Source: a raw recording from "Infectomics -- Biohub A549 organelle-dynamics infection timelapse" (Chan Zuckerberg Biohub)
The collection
Live A549 human lung adenocarcinoma cells carrying fluorescent reporters are filmed on Mantis, a combined label-free and light-sheet microscope, with or without flavivirus, to follow cell organisation during infection. With this marker there are 16 Zika fields (B4) and 4 uninfected fields (A4). Fields of one well may overlap, so they are not independent replicates.

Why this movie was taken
It is one of the Zika fields, MOI 5, and was not chosen for what it shows. Left: fluorescence; green is G3BP1, a cytosolic protein that gathers in stress granules; magenta is pAL17, a viral infection reporter. From general knowledge, not the record, such sensors are anchored in the endoplasmic reticulum and move into the nucleus once cut by the viral protease. Right: label-free phase of the same field, one plane. 0.227 µm per pixel; 67 frames, 30 min apart, about 3 to 36 h after infection, taking the archive's 'hours post perturbation' as the first frame. Fluorescence is a projection that may not span the cells' depth, shown at gamma 0.7 with fixed contrast; bright parts can saturate. No bleaching, drift or focus correction was added.

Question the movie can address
Do the distributions of the infection reporter and G3BP1, and cell shape and number, change over time, and do cells differ?

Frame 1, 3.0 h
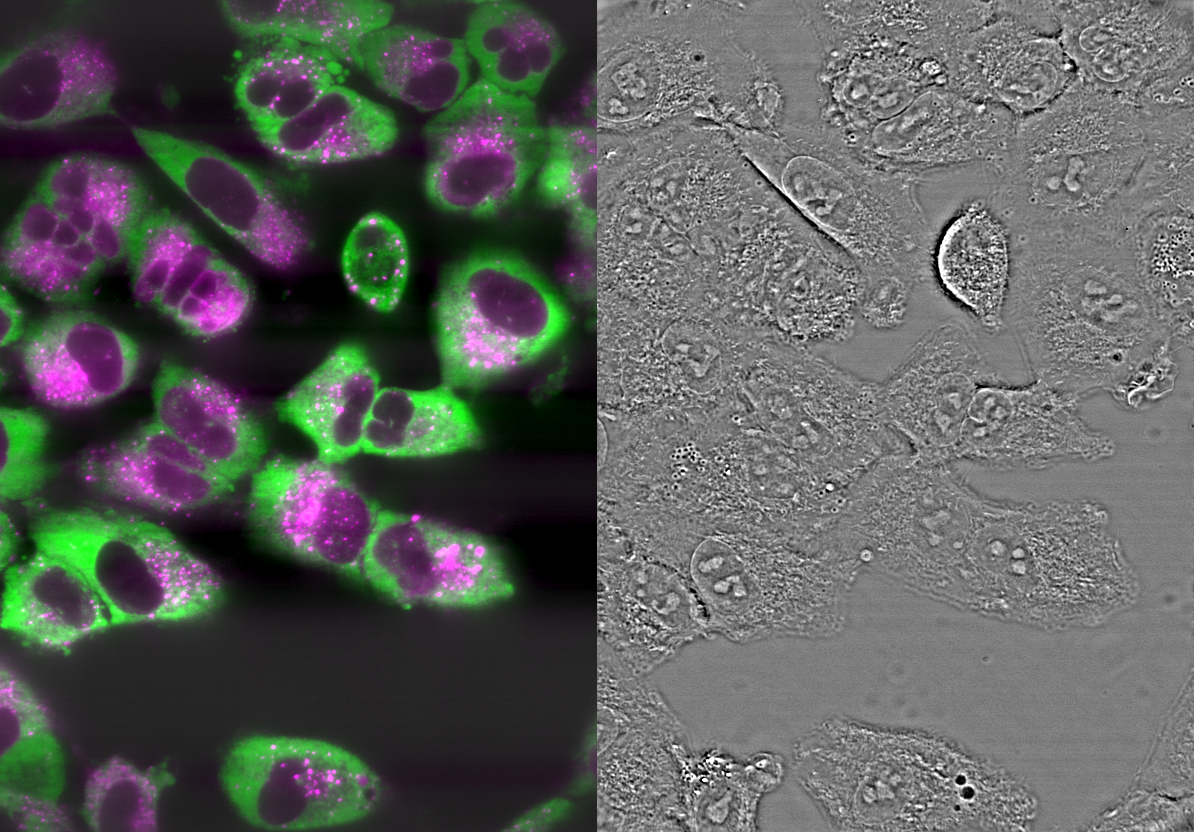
These A549 lung carcinoma cells carry two probes of a Zika infection that has barely begun. Zika enters by endocytosis and translates its RNA at the endoplasmic reticulum (ER), where its NS2B-NS3 protease is made. If pAL17 works like other ER-anchored sensors, cleavage should release its fluorescent part into the nucleus. G3BP1 is normally dispersed in the cytosol and condenses with stalled mRNAs into stress granules when translation initiation is blocked. Flaviviruses are known to restrain that response, so infection need not produce granules.

At 3 h most cells look unstressed: G3BP1 fills the cytoplasm smoothly and stays out of the nuclei, and phase shows flat, spread cells with distinct nucleoli. G3BP1 level varies widely between neighbours, probably from unequal expression. The reporter is mainly cytoplasmic, concentrated beside the nucleus in a haze and bright puncta, with only weak nuclear signal, so no cell shows clear protease activation. The puncta may be reporter in lysosomes or aggregates; they are not evidence of viral replication. Faint nuclear signal could be uncleaved background or projected cytoplasm.

Cells already differ: some have multiple or lobed nuclei, and one is compact and refractile, perhaps dividing, detaching or unwell. Such features this early probably predate infection.

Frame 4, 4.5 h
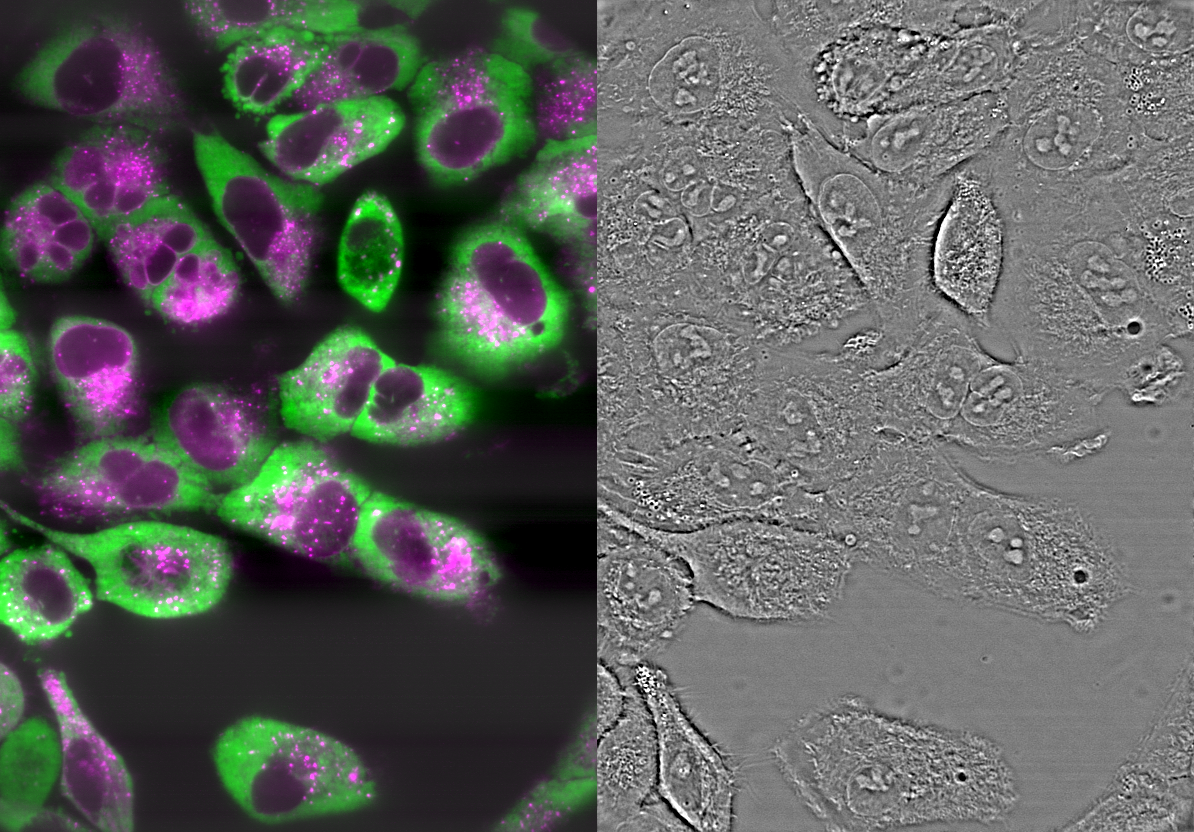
The clearest change is a host cell-cycle event rather than an infection response: one high-G3BP1 cell beside the open area is probably entering mitosis. Until 4.0 h its nucleus excluded G3BP1. By 4.5 h G3BP1 has spread into that space, reporter puncta lie over the centre, and phase no longer shows a distinct nuclear rim or nucleoli. Nuclear envelope breakdown would explain all of this, though no chromosomes are labelled; a later division would confirm it.

The other cells keep migrating and reshaping. The cluster of small nuclei noted earlier resolves into two neighbouring cells, each still with a lobed or fragmented nucleus. A blebbed cell near the lower edge stretches into a spindle by 3.5 h. The compact cell remains attached and undivided, which weakens the idea that it was dividing.

The reporter remains cytoplasmic with no sustained nuclear gain, and G3BP1 forms no clear granules, so protease activity and stress-granule assembly are still undetected, as expected this early.

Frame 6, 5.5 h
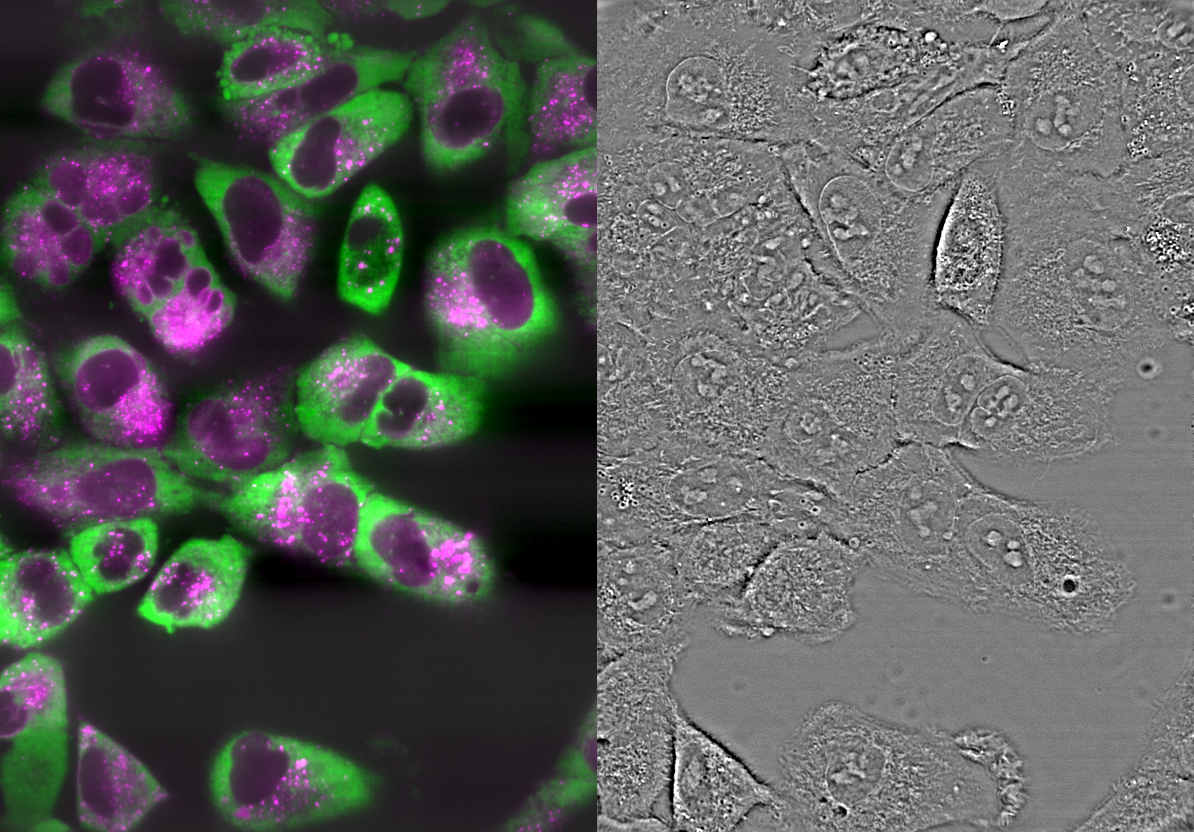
The high-G3BP1 cell beside the open area completes mitosis, confirming the nuclear envelope breakdown inferred at 4.5 h. By 5.0 h it has pulled in its long process and rounded up, held to the substrate by fine retraction fibres. Two parallel bands excluding G3BP1, with G3BP1 between them, fit separating chromosome sets in anaphase. By 5.5 h two daughters lie side by side and are already flattening. Each has a central region that excludes G3BP1 again, as expected once nuclear envelopes re-form. Both daughters inherit reporter puncta, now clustered over or beside their new nuclei; this is probably partitioning of existing material rather than protease-driven nuclear entry.

Virus exposure has therefore not stopped this cell from dividing, although whether it is infected is unknown. The spindle-shaped cell near the lower edge broadens into a triangle, while the compact cell stays attached and undivided. Elsewhere, the reporter remains mainly cytoplasmic and G3BP1 diffuse, so neither protease activation nor stress-granule assembly is evident.

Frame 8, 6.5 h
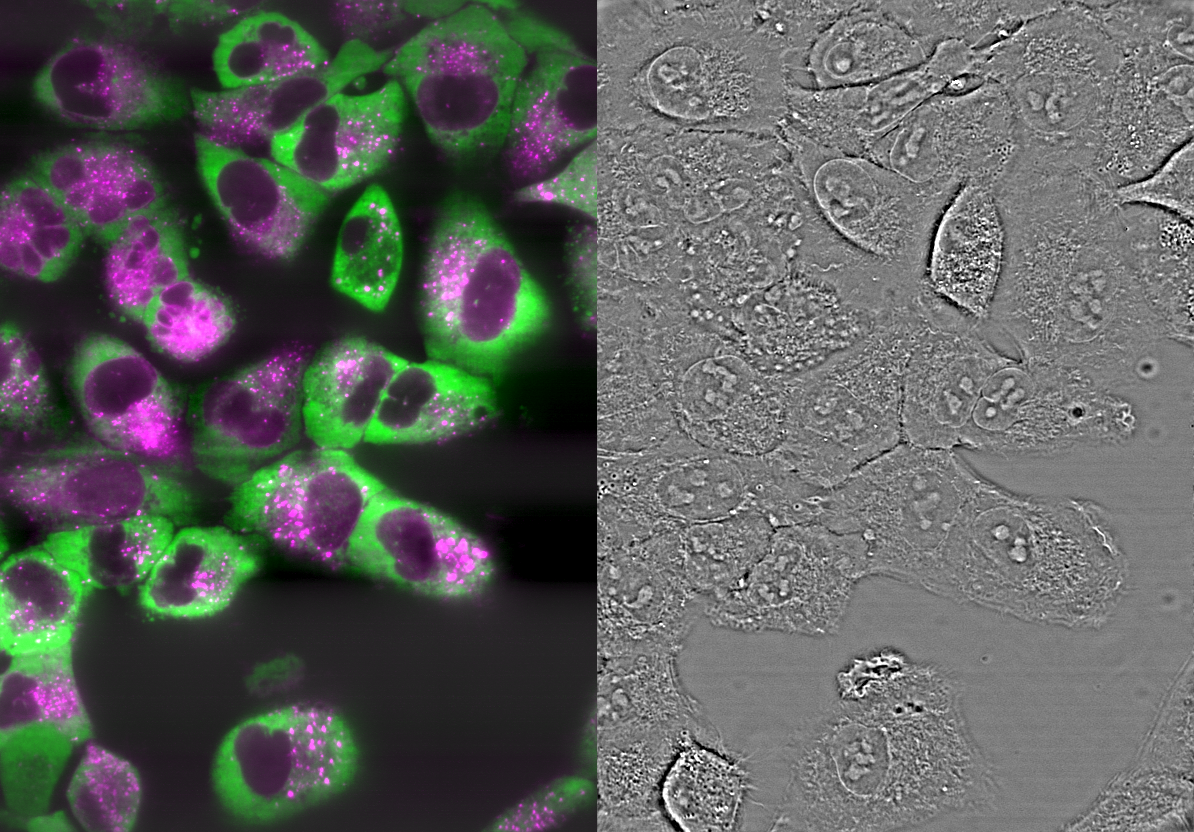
The cells are still mainly remodelling their adhesions and cortex, with no clear infection response. Near the upper edge, a cell that was rough and blebbing at 5.5 h loses its G3BP1-filled blebs and flattens, showing a smooth outline and distinct nucleus. Its blebbing was therefore reversible, arguing against apoptosis. The triangular cell near the lower edge rounds by 6.0 h, leaving thin retraction fibres, then becomes angular again without visibly dividing, probably through actomyosin contraction and re-adhesion. The isolated cell beside it moves its ruffling edge from one flank to another, suggesting a new direction of protrusion.

The mitotic daughters flatten further and nucleoli become visible, as expected on return to interphase. One cell with lobed nuclei narrows between two nuclear groups; it may be pulling apart, but completed separation is not clear.

Reporter remains stronger in cytoplasm than nuclei, and G3BP1 remains diffuse, so neither protease activation nor stress granules are evident.

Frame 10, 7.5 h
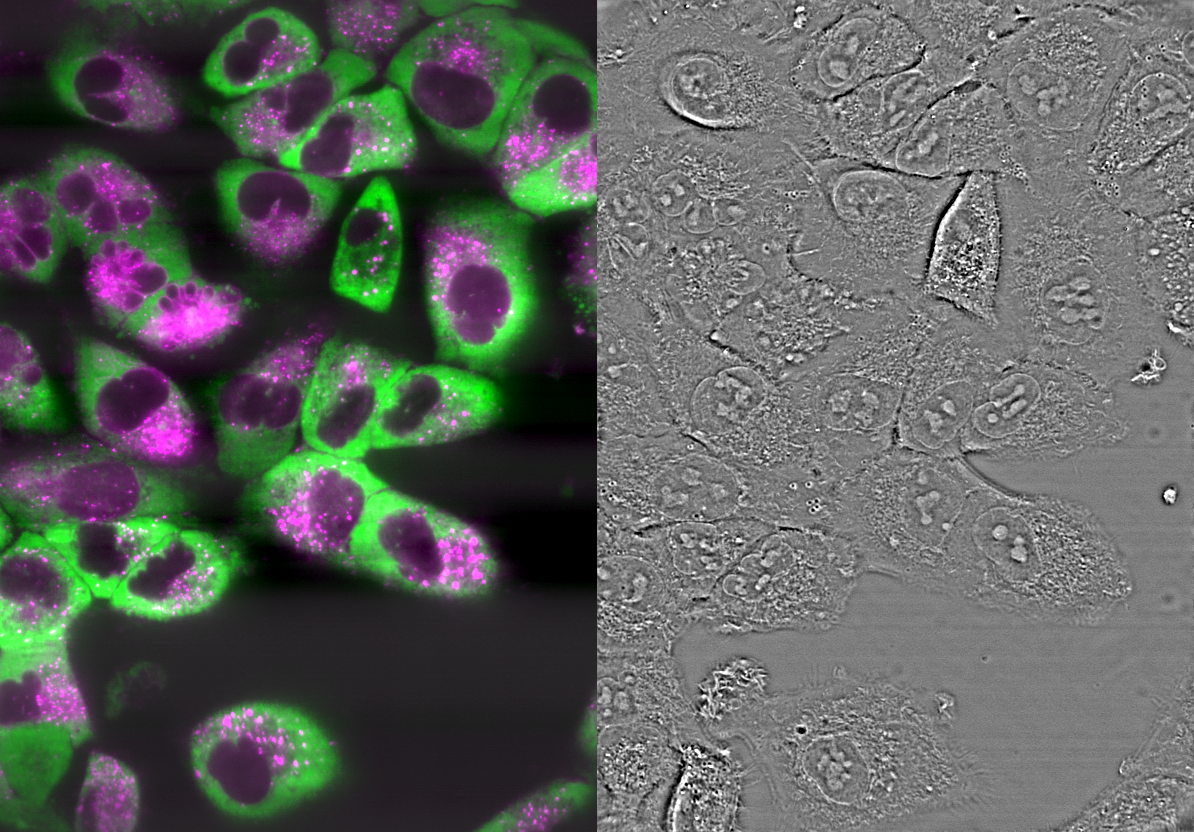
The infection readouts stay quiet while the cortex and nuclei keep changing shape. A cell near the upper edge puts out G3BP1-filled blebs at 7.0 h and is smooth again by 7.5 h, so blebbing here can reverse within about half an hour, probably through local failure and repair of cortical actin. The triangular cell near the lower edge also rounds and re-extends again, still without dividing. The isolated cell beside it keeps its ruffle on the flank it had turned toward, and its body shifts the same way.

Reporter-labelled streaks now reach into two nuclei, one of which becomes kidney-shaped around its juxtanuclear reporter cluster. These are probably ER or nuclear-envelope folds pushed in by cytoskeletal force. Protease release should instead fill the nucleus evenly, so I do not read them as cleavage.

The two cells with lobed nuclei spread, and their nuclear groups move apart, but both keep their lobes. Nuclei otherwise stay dimmer than perinuclear reporter, and G3BP1 forms no convincing granules.

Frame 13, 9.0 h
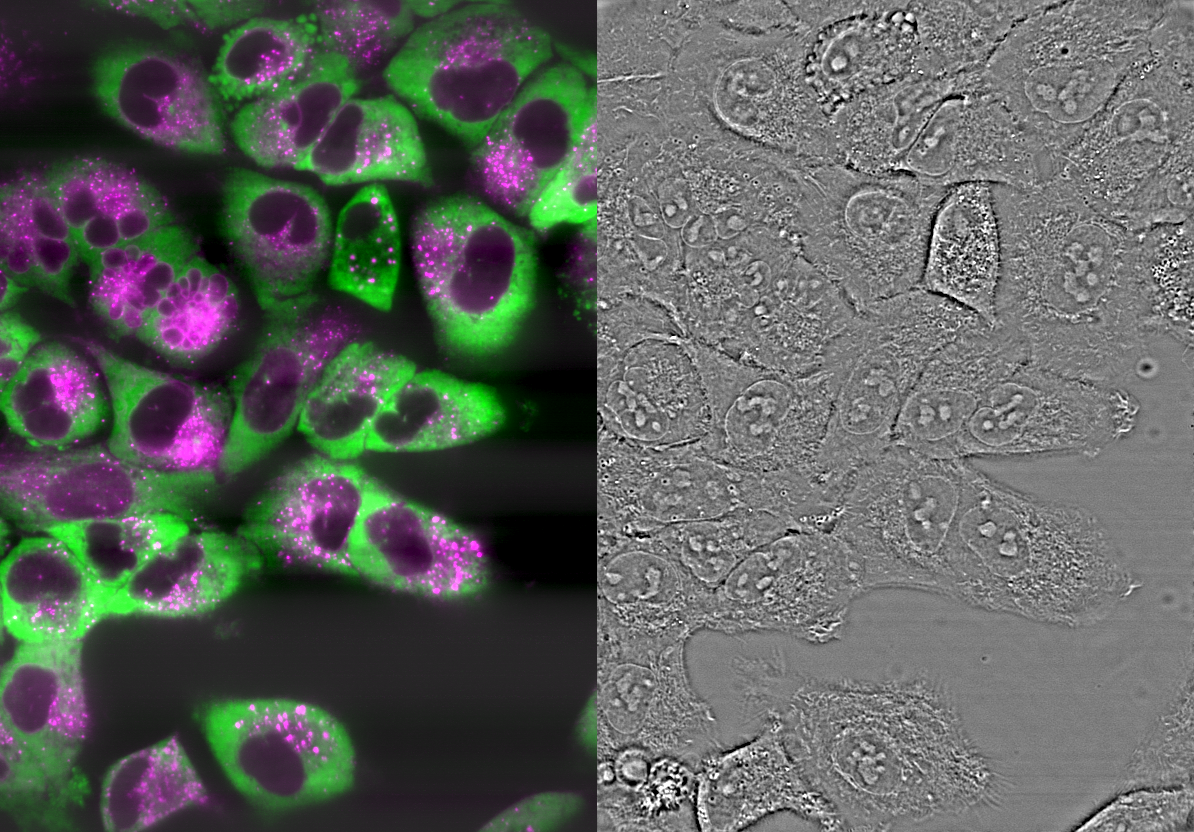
The main change is cortical instability, now more severe in one cell at the lower-left corner. Its smooth G3BP1-filled cytoplasm breaks into large round blebs at 8.0 h. By 9.0 h only dim, hazy G3BP1 remains there, while phase still shows refractile blebs. This may be early death or detachment, but lifting above the imaged depth would also dim G3BP1, and nothing ties it to infection.

Near the upper edge, a cell is ringed by small blebs at 8.5 and 9.0 h. Its G3BP1 and nuclear outline persist, so the cell still appears intact. The triangular cell contracts, then re-spreads by 9.0 h, still undivided. The isolated cell raises a broad ruffle on its opposite flank at 8.5 h that is gone by 9.0 h, so its direction is not settled.

Reporter streaks or clusters still indent several nuclei, including one mitotic daughter's, and the lobed nuclei keep their lobes. No nucleus fills with reporter and G3BP1 remains diffuse, so protease activation and stress granules are still undetected.

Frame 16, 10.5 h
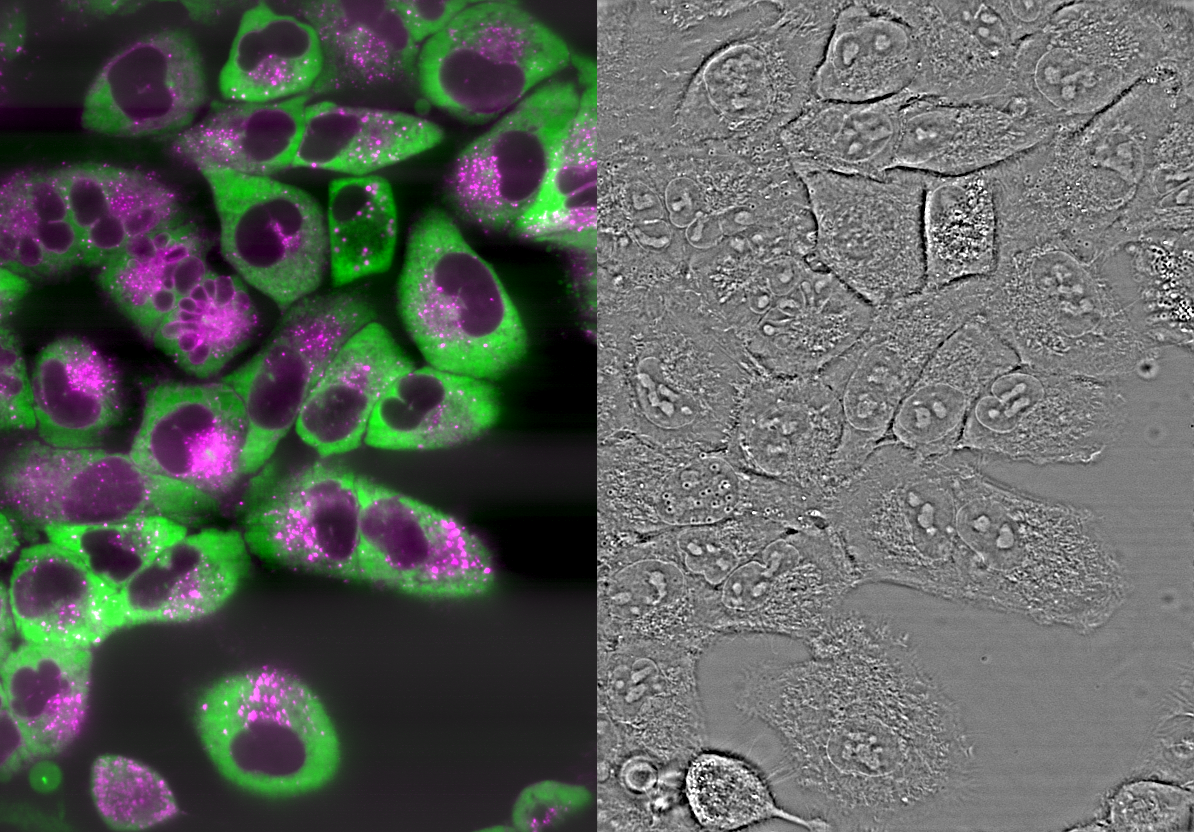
The interval separates reversible cortical blebbing from what now looks like cell loss. Near the upper edge, the blebbing cell still carries blebs at 9.5 h, then becomes smooth by 10.0 h, with G3BP1 intact and its nucleus sharply excluded. This fits repeated contraction and cortical repair rather than death. At the lower-left corner, the G3BP1 haze disappears and the refractile blebs dwindle to a few round bodies, one still containing G3BP1. Death with fragmentation is now more likely than simple lifting, but a Zika cause remains unproven.

The neighbouring triangular cell rounds by 10.0 h and trails a thin process at 10.5 h, undivided, its nucleus no longer distinct in G3BP1, probably because it is thicker. The isolated cell ruffles toward the sheet, then extends a broad lamella there, with reporter puncta clustered on that side.

Lobed nuclei still fan around bright reporter clusters. No nucleus gains reporter throughout, and G3BP1 forms no convincing granules, so protease activation and stress-granule assembly remain undetected.

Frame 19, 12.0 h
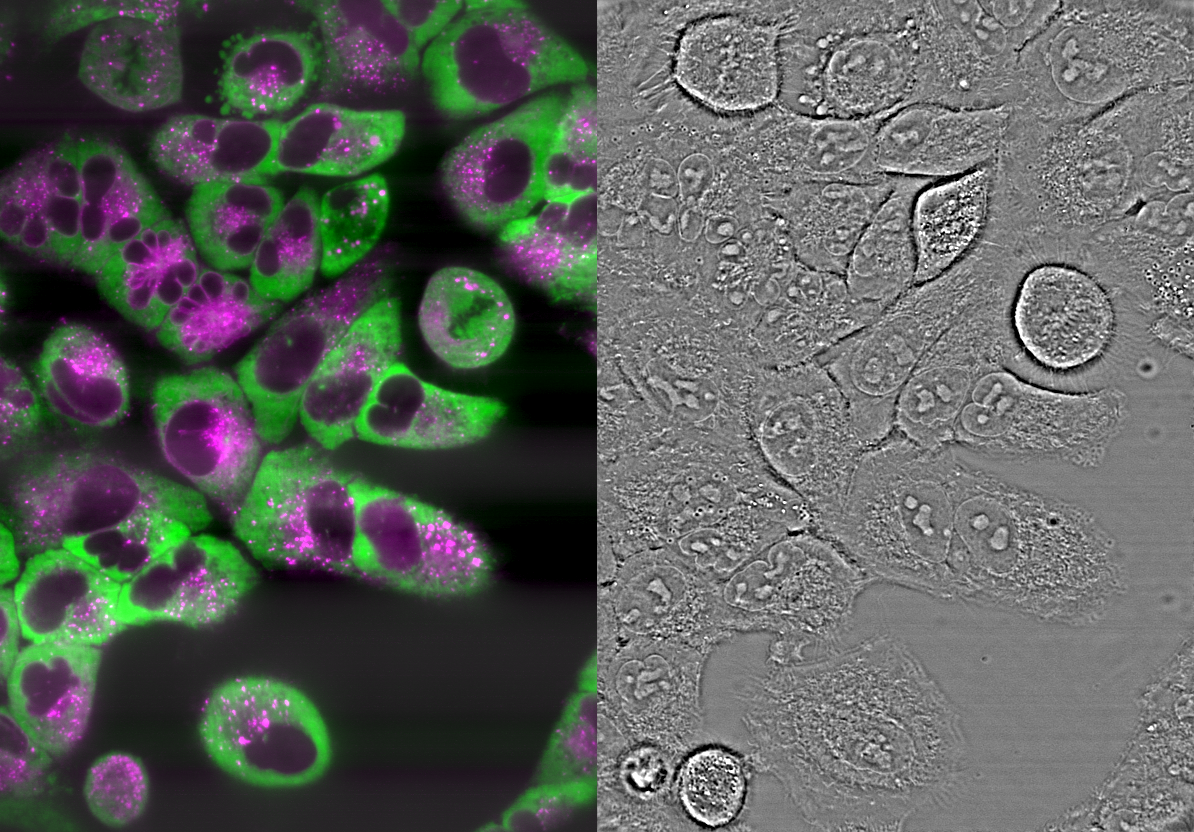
Three cells enter mitosis within about 90 minutes, so exposure to Zika has not imposed a general cell-cycle block, though whether these cells are infected is unknown. The neighbour of the compact cell rounds by 11.0 h with a dark bar that excludes G3BP1, fitting a metaphase plate, and is two cells by 11.5 h. By 12.0 h both daughters spread, their nuclei curved or lobed around reporter clusters. Some lobed nuclei may therefore arise as envelopes re-form around trapped membrane. The large cell facing the open area loses its nuclear boundary by 11.5 h, then rounds with its own plate. The upper-left cell rounds on retraction fibres by 12.0 h, G3BP1 now in its centre.

Each showed a reporter streak or cluster indenting its nucleus beforehand; centrosome-driven prophase folding could contribute, but non-dividing cells show them too.

The upper-edge cell blebs again from 11.5 h. The formerly triangular cell stays round without a plate, while its fragmented neighbour shrinks and loses its remaining G3BP1. In the pair at the open edge, one nucleus has filled evenly since about 10 h and now matches its own cytoplasm in reporter, while its partner's has darkened. This is the first candidate for protease release, though signal this strong was also seen over that nucleus at 3 to 5 h. No stress granules appear.

